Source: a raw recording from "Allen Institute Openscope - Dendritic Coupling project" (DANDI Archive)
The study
Awake, head-fixed mice, free to run on a wheel, watch Gabor-patch sequences and natural movies while two depths of visual cortex are imaged at once. The collection was made to test whether coupling between distal apical dendrites and cell bodies depends on how well visual input matches predictions.

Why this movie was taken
It is a session with regular sequences and no violations. Male mouse, 79 days old (Rbp4-Cre;Camk2a-tTA;Ai93), primary visual cortex, two-photon GCaMP6f in layer 5 pyramidal neurons (brighter when calcium rises with activity). Left: nominal depth 19 µm, aimed at apical dendrites. Right: nominal depth 353 µm, aimed at cell bodies. Contrast is fixed but set separately per panel; a bright cell can ghost at the same spot in the other panel. Blank screen 0 to 9.9 s, then Gabor sequences to the end (four 0.3 s images, then 0.3 s blank, every 1.5 s). Slow running (about 3 cm/s) is recorded at about 2 to 6 s, then almost none. 160 frames over 42.55 s, about 0.27 s apart, each averaging 3 raw frames (11.2 Hz), which blurs fast events. Motion-corrected and denoised by the authors; scale not recorded; view may be rotated or mirrored.

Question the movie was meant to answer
How does calcium signal in each plane behave over time during blank screen, Gabor sequences and running, and do the two planes change together?

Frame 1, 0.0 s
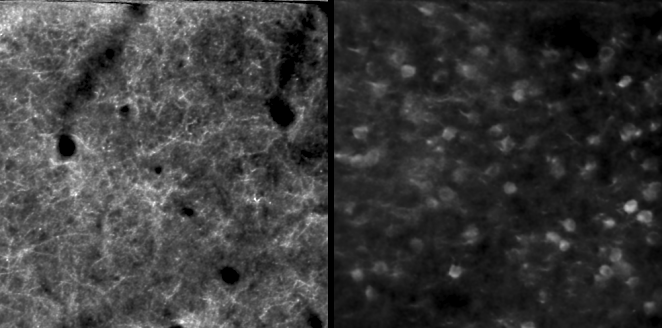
These are layer 5 pyramidal neurons, filmed at two levels of the same visual cortex. Each cell sends an apical dendrite up toward the pia, where it branches into a tuft. The tuft collects largely feedback and modulatory input, while basal dendrites near the soma receive more local and feedforward drive. In other studies, back-propagating spikes and dendritic calcium spikes link the two compartments, so calcium can rise in both or stay local to one. The experiment asks how tightly they are linked as a grey-screen baseline gives way to predictable Gabor sequences, with running as a proxy for arousal.

In the superficial plane, fine GCaMP6f-filled processes form a dense mesh, probably tuft branches from many cells, interrupted by unlabelled blood vessels that course along and dive into the cortex. In the deep plane, scattered somata are labelled: some are rings, because the indicator is largely kept out of the nucleus, and a few are brighter and more filled.

The mouse faces a blank screen and has not yet begun its recorded run. The bright somata could be active, but they could also express more indicator or be cut away from the nucleus; one frame gives no baseline. Nor can any branch be assigned to a soma here.

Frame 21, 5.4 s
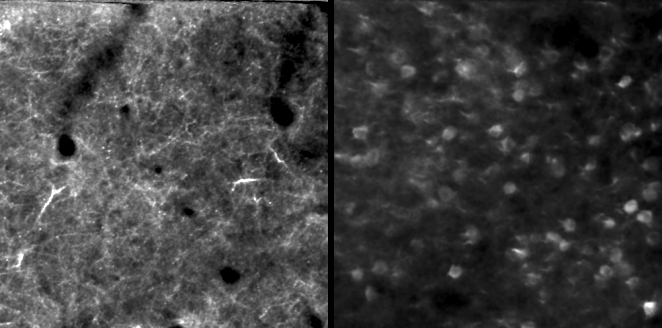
After a mostly quiet start, the network has produced a burst of calcium in both compartments. Several unbranched or forked tuft segments now stand out sharply from the mesh, while about ten deep-plane somata and processes brighten, one soma at the edge of the field especially strongly. All of this arose within about half a second. Calcium filling whole stretches of branch suggests regenerative events, either back-propagating spike bursts or dendritic calcium or NMDA spikes. The diffuse neuropil between them also brightens across nearly the whole of both planes, by about 2% at tuft depth and 3% at soma depth since 4.8 s, so many unresolved processes probably join in weakly. The active branches and somata do not overlie each other, so ghosting is unlikely, but shared timing does not show they belong to the same cells.

Earlier, a single soma flared from 2.1 s, peaked at 2.4 s and had largely faded by 3.5 s, with no obvious tuft partner; another at the field's edge rose modestly near 4.3 s. The screen stayed blank, so no visual stimulus explains the burst. It falls late in the run, making arousal a possible but unproven cause. Most initially bright somata held steady, favouring indicator level or resting calcium over transient activity.

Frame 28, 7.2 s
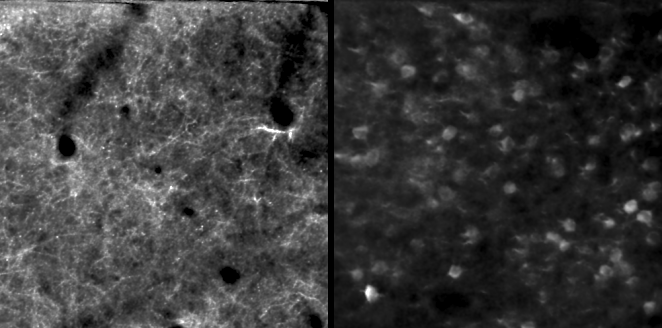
The synchronous burst has broken up into sparse, staggered events. Most of the active tuft segments dimmed sharply by 5.6 s and the remaining forked ones by 5.9 s, as did the brightest soma, at the field edge. Such quick clearance fits brief calcium entry followed by pumping and buffering, with GCaMP6f's own decay limiting what can be seen.

New events then came one or two at a time. A few short tuft segments brightened modestly at 6.4 to 6.7 s, one soma at the top edge peaked around 6.7 s, and a second, near the opposite edge, flared by 7.0 s, probably with a spike burst. Only afterwards, at 7.2 s, did a branched dendrite beside a descending vessel light up along its length. It was barely visible a frame earlier, so this looks like a branch-wide regenerative event. The lag from the somatic flare argues against simple shared timing, though these may be different cells.

Running has ended and the screen is still blank, so neither is needed for strong events.

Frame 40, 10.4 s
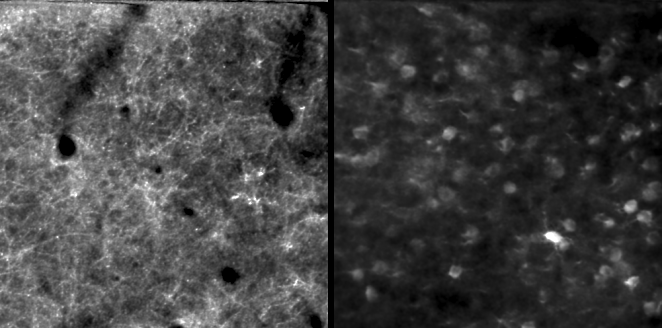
The first Gabor sequence is followed by a broad rise of calcium in both planes. From 9.9 to 10.4 s the diffuse neuropil brightens over nearly the whole field, by almost 5% at tuft depth and 3% at soma depth, the largest tuft-plane rise so far. This is probably weak activity in many unresolved processes, and its onset within about 0.3 s of the screen change makes visual drive likely, though one onset cannot prove it. Visually driven neuropil is known to be more reliable than single cells in mouse V1, in layer 2/3 (PMC5519560). Against it, only a few elements respond strongly: a cluster of short tuft segments, and one soma that probably fires a spike burst, with a second brightening near the edge. The cluster has no bright soma at its matching spot, so it is probably dendritic; two smaller superficial patches coincide with active somata and could be ghosts.

Before onset, the vessel-side branch faded by about 8 s and another tuft branch flashed at 7.5 s. The soma of 2.4 s fired again at 8.8 to 9.1 s, and the top-edge soma of 6.7 s rose weakly at 9.1 s. At 9.4 to 9.6 s several tuft segments flashed in step with an edge soma lying well away from them. They could be one cell, but this is a single coincidence on a blank screen.

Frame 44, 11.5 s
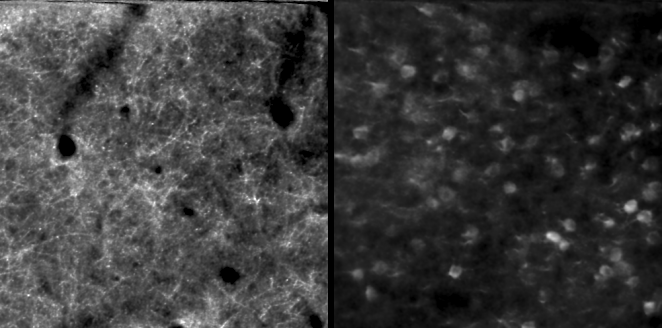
The first sequence ends with calcium clearing from the early responders while different neurites and cells take over briefly, so activity passes between sparse elements. The diffuse neuropil rise in both planes peaks at 10.4 to 10.7 s and is back near its earlier level by 11.5 s, so the broad response is brief. The strongly active soma dims only slightly by 10.7 s, then declines steadily to 11.5 s. The tuft cluster dims sharply by 11.0 s and fades to a small branched core. Its faster loss probably reflects quicker clearance from thin dendrites, but these may be different cells.

Meanwhile a tuft segment near a vessel, already raised at 10.4 s, peaks at 10.7 s and fades. Several short segments near the opposite edge switch on at 11.0 s, peak at 11.2 s and largely vanish by 11.5 s; a corner soma, the one that fired in the 5.4 s burst, peaks at 11.0 s, close in time but not demonstrably connected. These segments have no matching bright somata, so they are probably genuine dendritic events.

The two suspect superficial patches fade alongside their overlying somata, which fits ghosting without excluding coupling. The second sequence, begun about 11.4 s, is too recent to judge.

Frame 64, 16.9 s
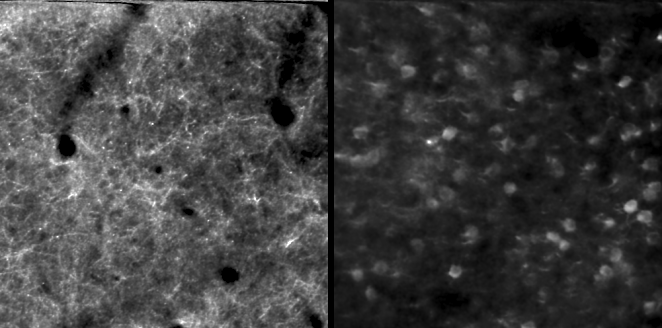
The network stays sparse through the next sequences, but the same elements begin to return. The soma and corner cell active in the first sequence drift back toward baseline. The soma that flared at 2.4 and 8.8 s then fires a third time, jumping at 14.2 s, peaking at 14.5 s and fading by 15.8 s, probably after its largest burst yet. It fired twice on the blank screen, so a sequence is not needed to drive it. A tiny superficial patch at its matching spot could be its ghost.

At 14.2 s a long tuft branch and a short segment near the edge also brighten. At 14.7 to 15.0 s several separate tuft segments flash intensely, including a fork and a segment beside a vessel, then vanish by 15.3 s. A soma at the field edge brightens in the same two frames and fades with them. It lies far from these segments, so this is not ghosting, and they may be parts of one cell, though one coincidence is weak evidence. The short edge segment brightens again at 16.9 s, so it can be re-excited within seconds.

Also at 16.9 s, a spot smaller than a soma lights up in the deep plane, perhaps an apical trunk in cross-section from a deeper cell. With the animal nearly still, running is unlikely to drive this. The events fall at different sequence phases.

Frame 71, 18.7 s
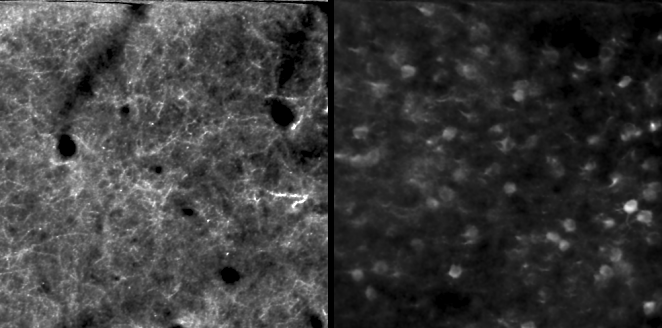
Calcium rises in both planes soon after the sequence that began at about 17.4 s, and a separate tuft dendrite follows later. The short edge segment and small deep spot active at 16.9 s both fade by 17.4 s. One deep-plane soma then brightens by 17.7 s and first peaks at 17.9 s, together with a corner soma and a curved neurite, probably a dendrite or a cell just out of focus; an edge soma peaks at 18.2 s. Short mid-field tuft segments rise at 17.7 to 17.9 s in step with the first soma and fade with it. They lie well away from it, so bleed-through cannot explain them, and shared timing makes one cell or common input possible. By 18.5 s the soma's transient has more than halved, though it still looks bright because its resting level is high.

In the superficial plane, a forked dendrite is faint at 18.5 s and bright at 18.7 s, with segments beside the large vessel. Part of it lies near the bright soma's matching spot, but it is branched and lights up about a second after that soma's rise, so it is not a simple ghost. Back-propagation takes milliseconds, so the lag suggests a separate dendritic event or a different cell, and no deep soma rises with it.

This is one trial and cannot establish stimulus locking.

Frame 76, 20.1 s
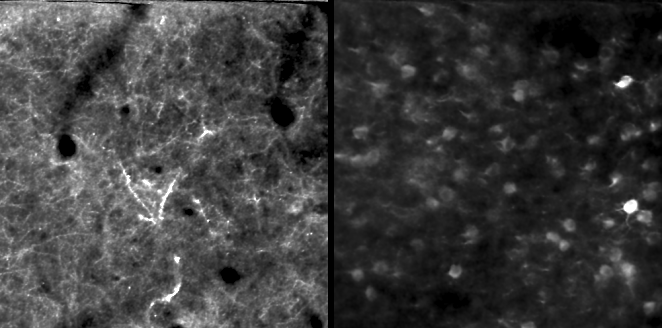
Calcium now spreads across several tuft branches as two deep-plane somata grow brighter, so both planes are strongly active together. The forked dendrite dims by 19.0 s and is nearly gone by 19.3 s, while the soma it lay near dips, then climbs to a new peak at 20.1 s. A rounded glow appears in the tuft plane at that soma's spot as it brightens; it has the soma's shape, unlike the fork, so it is probably a ghost and the fork was a genuine dendrite.

At 19.3 s a short segment and a branched neurite near a small vessel light up, then dim by 19.8 s. The small curved deep-plane element of 17.9 s brightens in the same frames. Several other branches switch on at 19.8 s, including a V whose arms meet at one point, probably sister branches of one tuft, and a separate curved branch. They strengthen by 20.1 s without a soma at their own spots. The mid-field segments that rose with the bright soma at 17.9 s do so again, which strengthens that possible link. A second soma and a weaker one toward the lower edge rise in the same frames as the V and curved branch.

This falls within the sequence begun at about 18.9 s. Some elements return from the previous sequence and others are new, so stimulus drive and common spontaneous input both remain possible.

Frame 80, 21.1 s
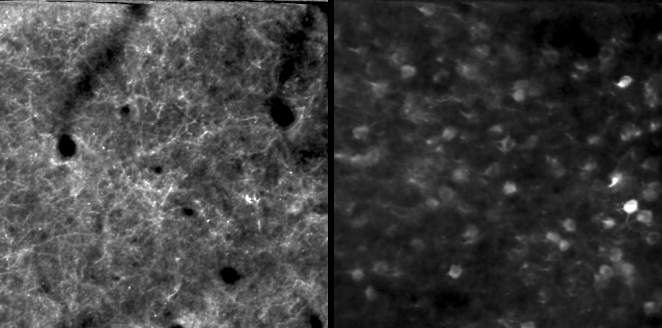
The tuft branches shut down quickly while the deep somata hold more of their calcium, so the joint activity of the last note separates. Both arms of the V, the curved branch and the branched neurite above them lose most of their signal by 20.3 s and leave only faint remnants by 20.6 s. This shared decline suggests that calcium entry stopped in all of them at about the same time, whether they belong to one tuft or to several. The brightest deep-plane soma dims only partly and levels off from 20.6 s, while a second falls to about half. Thin dendrites clear calcium faster, but the plateau suggests that some somatic firing continues; display saturation hides part of the decline.

New activity then starts elsewhere. A small forked tuft segment and a short process below it brighten at 20.9 s. The fork grows stronger at 21.1 s, when a small deep-plane element also flares. It is the curved neurite or partly out-of-focus cell already active at 17.9 and 19.3 s, so it now fires a third time in about three seconds. The fork and this element do not overlie each other, so ghosting is unlikely. Both follow the sequence begun at about 20.4 s, but the small element fired at different delays in the two earlier sequences, so stimulus locking remains unproven.

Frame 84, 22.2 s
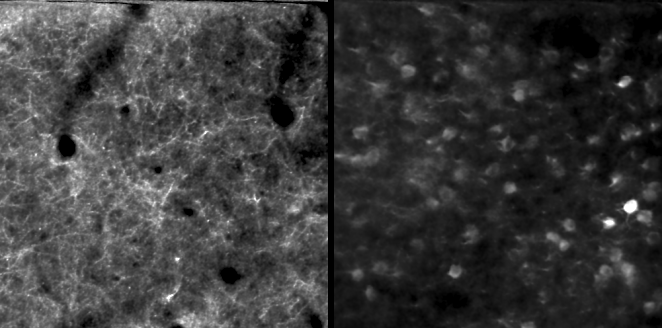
The bright deep-plane soma is driven again: after a low point near 20.9 s it jumps at 21.4 s, and the thin process leaving it stands out more clearly. This renewed rise favours continued firing over slow clearance, the two options left open in the last note. A neighbouring soma brightens alongside it, peaks around 21.7 s and then eases, while the small element that flared at 21.1 s declines steadily to 22.2 s.

In the superficial plane, the small fork shrinks to a faint core. At 21.4 s a short tuft segment and a cluster near small vessels light up together. These are the mid-field segments that rose with the bright soma at 17.9 and 20.1 s, and this is their third rise in step with it. They lie far from its ghost, so they are the best candidates so far for its own tuft, although shared input to another cell would look the same. Two diffuse superficial patches match the bright somata and are probably ghosts. At 22.2 s the lower curved branch that fired at 20.1 s brightens again, and the weak soma that rose with it then rises with it again, a second possible partnership.

The 21.4 s activity comes late in one sequence and the last event early in the next, so no common phase emerges for these individual elements.

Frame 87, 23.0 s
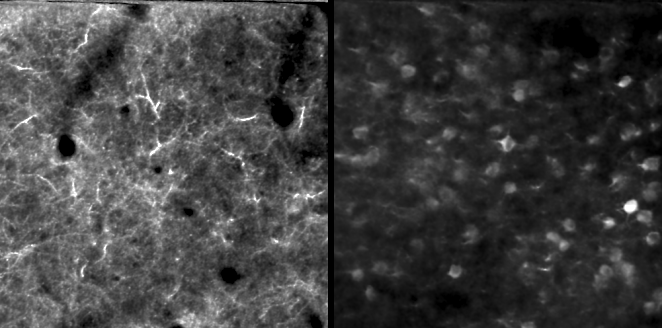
Tuft branches across much of the field now fire together, in the most widespread dendritic event so far. It builds from a few sites: small spots brighten at 22.5 s, then a segment beside the edge vessel and short processes at 22.7 s. By 23.0 s more than a dozen segments, several of them forked, are bright. The vessels and mesh stay in place, so a focal shift is unlikely. Such scattered branches probably belong to several cells recruited by shared input or arousal, although one tuft could supply some of them.

The deep plane joins only partly. A small neurite and one edge soma peak at 22.7 s. Then, at 23.0 s, a star-shaped cell and another edge soma rise together from baseline, while the earlier bright pair dims. The central forks and the segment beside the vessel are those that flashed at 14.7 to 15.0 s, and the edge soma rising with them is the one that rose then. The star-shaped cell stayed flat at that time. The edge soma is therefore a better candidate partner for the forks, even though one fork lies near the star cell's matching spot.

Running is almost absent, and this falls late in a sequence. The forks fired early in a sequence before, so no fixed stimulus phase explains them.

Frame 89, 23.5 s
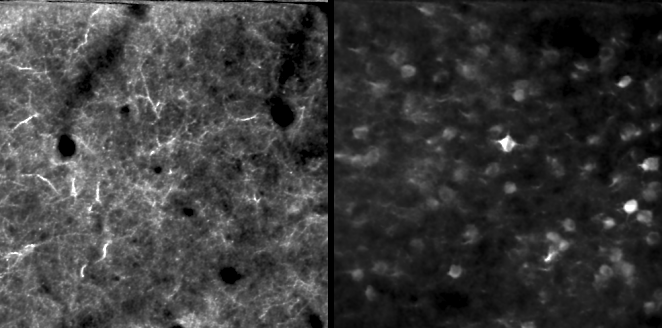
The widespread tuft event peaks at 23.3 s and then breaks up, showing that it was several overlapping events rather than one uniform wave. A beaded segment and branches near one edge are already dark when the two central forks reach their brightest. The forks, apparently joined by a thin process, rise and dim together, as they did at 14.7 to 15.0 s, so they probably belong to one dendrite. Farther toward the opposite side, segments that were weaker at 23.0 s also peak at 23.3 s and keep more of their signal at 23.5 s, perhaps because calcium entry began later or lasted longer there.

Deep-plane calcium outlasts the forks: the star-shaped cell peaks at 23.3 s and is still bright at 23.5 s, and the edge soma keeps over half its rise while the forks keep about a third. A short process beside a soma cluster becomes stronger. The edge soma has now risen with the forks on both occasions and the star cell on only one, so coupled compartments with slower somatic clearance fit the edge soma better. The star cell was probably recruited separately in the same network event, together with some of the other branches.

The peak falls in the blank before the sequence starting at about 23.4 s, so that sequence did not trigger it.

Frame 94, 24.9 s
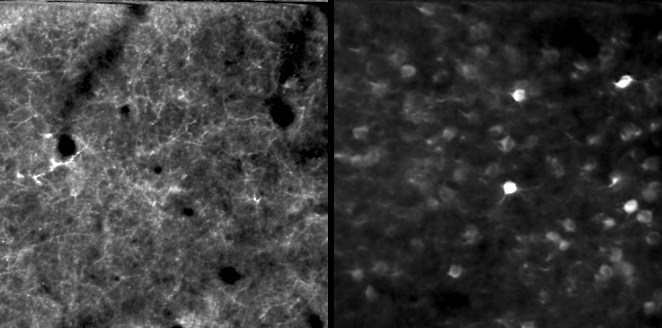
The network falls quiet, then a new, smaller group becomes active in both planes. The remaining tuft segments lose nearly all their signal by 23.8 s, so calcium entry has stopped even in those that outlasted the forks. The star-shaped cell instead declines gradually until about 24.4 s, which fits slower clearance from a soma without renewed firing. The bright soma last driven at 21.4 s continues a slow decline.

By 24.6 s another soma and the small streak-like element of 21.1 s brighten. At 24.9 s that soma is intense, its dendrites are visible, and two more somata flare, probably from spike bursts. A branched dendrite skirting a descending vessel, barely raised at 24.6 s, also lights up along its length, suggesting a regenerative event. No bright soma lies at its matching spot, so it is not a ghost; it rises within a frame of these somata and could belong to any of them. Diffuse superficial patches match two of the flaring somata and are probably ghosts, while the third shows little above background.

The rise begins before the sequence due at about 24.9 s. Like the 23.3 s peak, it falls near a sequence's end, but mostly different elements respond, so locking remains unproven.

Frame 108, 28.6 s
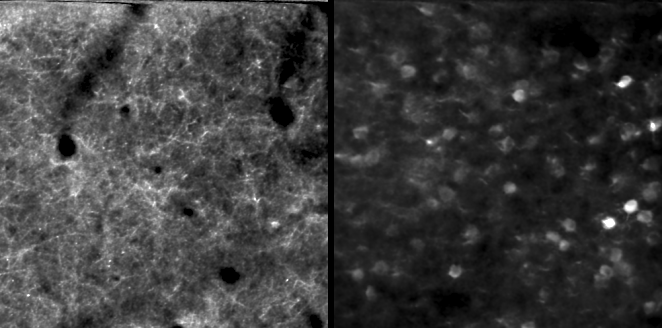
Deep-plane cells take turns firing, and the tuft plane answers only some of them. The vessel-side branch loses its signal by 25.4 s. The most intense soma of the last note fades gradually and its dendrites disappear from view, as expected when calcium clears from a large compartment without renewed firing. The streak-like element instead climbs to its strongest peak at 25.7 s, and the tuft segments that rose with it at 19.3 s brighten weakly in the same frames.

At 26.0 s the bright soma near the edge surges again, revealing a dendrite, then slowly dims: it was driven again, so high resting signal alone cannot explain it. The mid-field tuft segments that rose with it at 17.9, 20.1 and 21.4 s flash at 26.0 s too and are dark again by 26.5 s. Four matched rises make a link between them more likely, whether they are one cell or driven together.

Other somata fire with little visible dendritic counterpart. A neighbour flares at 28.1 s and peaks at 28.4 s, and another edge cell and a small spot brighten at 28.6 s. The superficial patch matching the neighbour is probably its ghost. Tufts belonging to these cells may lie outside the imaged plane. These deep-plane rises straddle different sequence phases.

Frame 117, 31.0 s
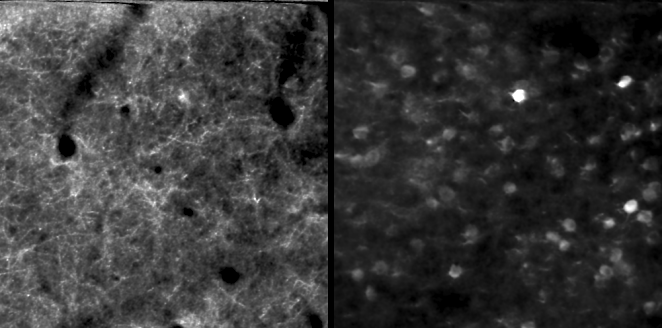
One of the strongest deep-plane events occurs together with scattered tuft branches, then both planes fall quiet until one soma fires alone. At 28.6 to 28.9 s at least six deep-plane cells or processes brighten, including an edge soma whose dendrite becomes visible, a second edge cell, a small spot and the mid-field soma. At 28.9 s several separate tuft segments flash, including a beaded one and mid-field segments, and the neuropil rises slightly in both planes. The mid-field segments are those that repeatedly rose with the bright soma near the edge, and that soma rises again by 29.2 s. By 29.4 s little of the tuft signal remains. The edge soma declines more slowly, consistent with slower clearance or some continued firing.

From 30.0 to 30.5 s there is little new activity although a sequence began at about 29.4 s, so a sequence does not reliably recruit visible events. The mid-field soma then flares from 30.8 s and peaks at 31.0 s, probably from a spike burst. It rises around the next sequence's onset, too close to attribute to it.

A superficial structure lies over this soma. At 28.9 s it was sharp, branched and strong for a modest somatic rise, so it was probably a real dendrite; the weaker, diffuse glow at 31.0 s is probably mostly ghost.

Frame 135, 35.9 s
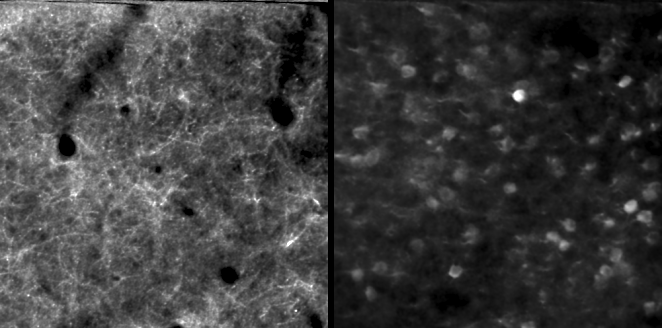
Somatic calcium now comes in repeated bouts, while the tufts stay mostly quiet until the end. The mid-field soma decays through 33.7 s, flares again at 34.3 to 34.5 s and is dimming by 35.9 s, probably after a second spike burst. A deep-plane soma elsewhere brightens at 31.8 s, eases by 32.4 s, peaks strongly at 32.9 s and is near baseline by 35.1 s, so the two cells fire largely out of step. An edge soma fades slowly throughout.

The superficial signal over the mid-field soma recovers with it but does not follow it in simple proportion. At 34.5 s it is more than twice as strong as at 31.0 s, and by 35.1 s it has halved while the soma is still very bright. A ghost should track its soma, so a dendrite there probably adds to the signal, although the soma's clipped brightness leaves some doubt. A long branch near one corner, active at 14.2 s, brightens at 34.5 to 35.1 s and fades. At 35.9 s two short segments farther along that edge light up, one of them the segment of 14.2 and 16.9 s. No matching somata flare, so these are probably genuine dendritic events from cells not identified here.

Both mid-field flares fall near sequence onsets (about 30.9 and 33.9 s), but the cell kept dimming through those at about 32.4 and 35.4 s; any stimulus drive is unreliable.

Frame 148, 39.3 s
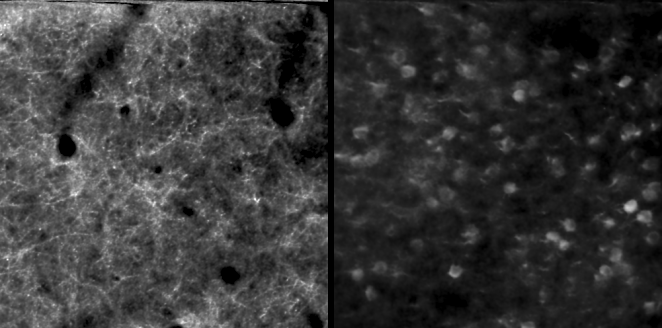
Separate dendrites take turns firing in the tuft plane, then it goes quiet, while the deep plane mainly clears calcium from an earlier somatic event. The two edge segments go dark by 36.4 s as a cluster of short, forked segments peaks nearby. This is the cluster that fired after the first Gabor onset at 10.4 s, but the soma that flared then stays flat now, so the two are probably not one cell. By 36.7 s the cluster is fading and a long branched dendrite beside and across a vessel fills with calcium along its length, side branch included. Its branch-wide signal suggests a regenerative event, and no soma at the matching spot or elsewhere in view rises with it. In other work almost all layer 5 tuft events were also seen at the soma (PMC6974354), so its cell body probably lies outside the imaged plane. It fades by 37.2 s; afterwards only isolated spots brighten, perhaps from local synaptic input.

The mid-field soma declines throughout, without a visible new burst, and its superficial patch fades with it, again fitting a ghost. A thin deep-plane neurite peaks at 38.5 s and is faint by 39.3 s.

The long dendrite lights up in the blank just before the sequence due at about 36.9 s, so that sequence did not trigger it, and the sequence from about 38.4 s brings little.

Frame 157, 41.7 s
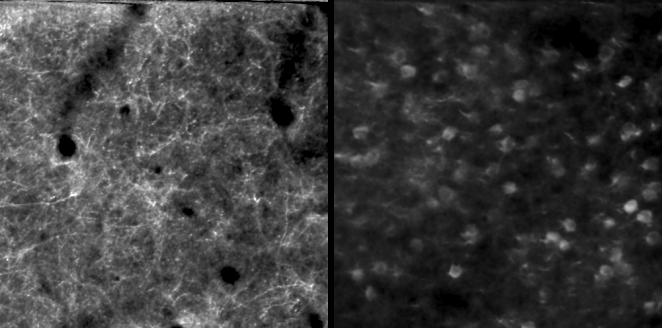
Different tuft dendrites again fire in turn, with weak but telling company in the deep plane. The small streak-like cell beside the bright edge somata, active several times since 12.8 s, rises at 39.6 s, peaks at 39.9 s with a short process visible, probably after a spike burst, and decays by 40.7 s. A branched dendrite beside the large surface vessel and a small fork at the opposite edge start at 40.1 s, are strongest at about 40.4 s and fade by 40.7 s. Neither overlies the active cell, so ghosting is unlikely, and they lag its peak by about half a second, so a shared cell is doubtful.

A long branch near one edge then rises from 40.7 s, peaks at 41.2 s and is faint by 41.7 s, while another near a corner stays modestly raised from 40.4 s on, so its calcium entry was probably prolonged or repeated. At 41.2 s the central fork and the segment beside the vessel flash together, the set that fired at 14.7 and 23.3 s. The edge soma that rose with them on both occasions rises again in the same frame, and the star-shaped cell stays flat. Three matches in three events make this the strongest candidate for a tuft and soma of one neuron in the movie.

The streak-like cell rises before the sequence due at about 39.9 s, and the 41.2 s flash falls in a blank, so neither supports a simple response to sequence onset.

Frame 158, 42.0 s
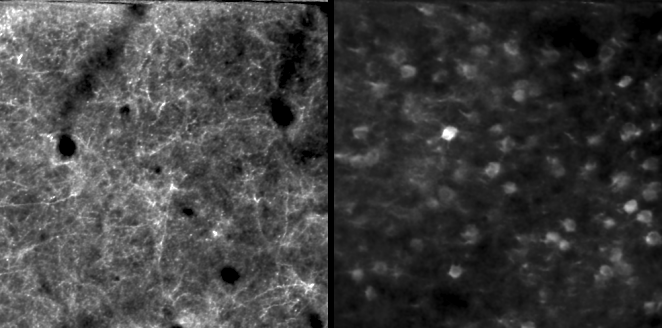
Several deep-plane neurons, scattered tuft branches and the diffuse neuropil of both planes gain calcium together within a single frame, one of the clearer moments of joint activity. The neuropil, already turning up at 41.7 s, is 3% above its usual level at tuft depth and 2% at soma depth by 42.0 s. One soma jumps from near its resting level to intense and reveals thin processes leaving it, probably after a spike burst. It is the cell that flared at 2.4, 8.8 and 14.2 s. A nearby cell brightens from a faint patch into a clear ring, as expected when calcium rises in cytoplasm around an indicator-poor nucleus. Another soma nearer the top edge and one at the side edge rise more modestly, while most cells stay steady.

In the tuft plane, segments beside a descending vessel and in one corner brighten, along with a mid-field branch and a spot near the opposite corner. The prolonged edge branch fades further. These new segments do not match the strongest soma, so they are probably not its ghost, but shared cells cannot be shown.

The rise comes about 0.6 s into the sequence due at 41.4 s, a delay like that of the neuropil rise after the first onset. Visual drive is possible, but inconsistent earlier responses leave spontaneous co-activation plausible.

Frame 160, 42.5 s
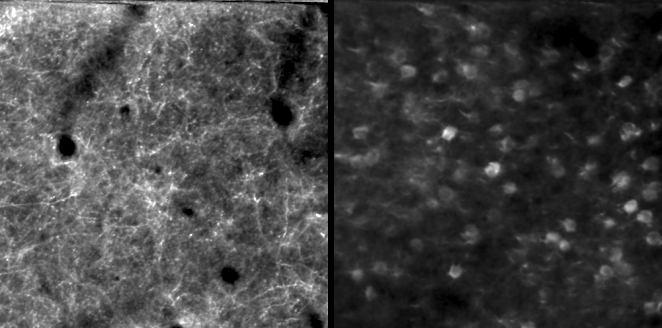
The focal events start to decay one by one, but the broad rise in both planes keeps growing. The diffuse neuropil climbs from 42.0 to 42.5 s, to nearly 6% above its usual level at tuft depth, the highest of the movie, and 3% at soma depth. Many unresolved processes are therefore probably still being recruited when the recording ends, and the full size of the event is unknown.

The brightest soma has passed its peak and dims from 42.3 s, its processes becoming less distinct, so calcium clearance now outpaces entry. The nearby ring-shaped cell instead doubles its rise at 42.3 s and stays bright at 42.5 s, probably after a later or longer spike burst. The soma nearer the top edge fades. In the tuft plane, the mid-field branch and vessel-side segment strengthen at 42.3 s but lose much of their signal by 42.5 s, and the corner segments dim. A short cluster that also fired at 10.4 and 36.4 s rises at 42.3 s, and a small fork near the lower edge, last active at 40.4 s, grows until 42.5 s.

This falls late in one sequence. Across the movie, strong events are sparse and staggered in both planes, whereas the diffuse neuropil signal of the two planes rises and falls largely together.

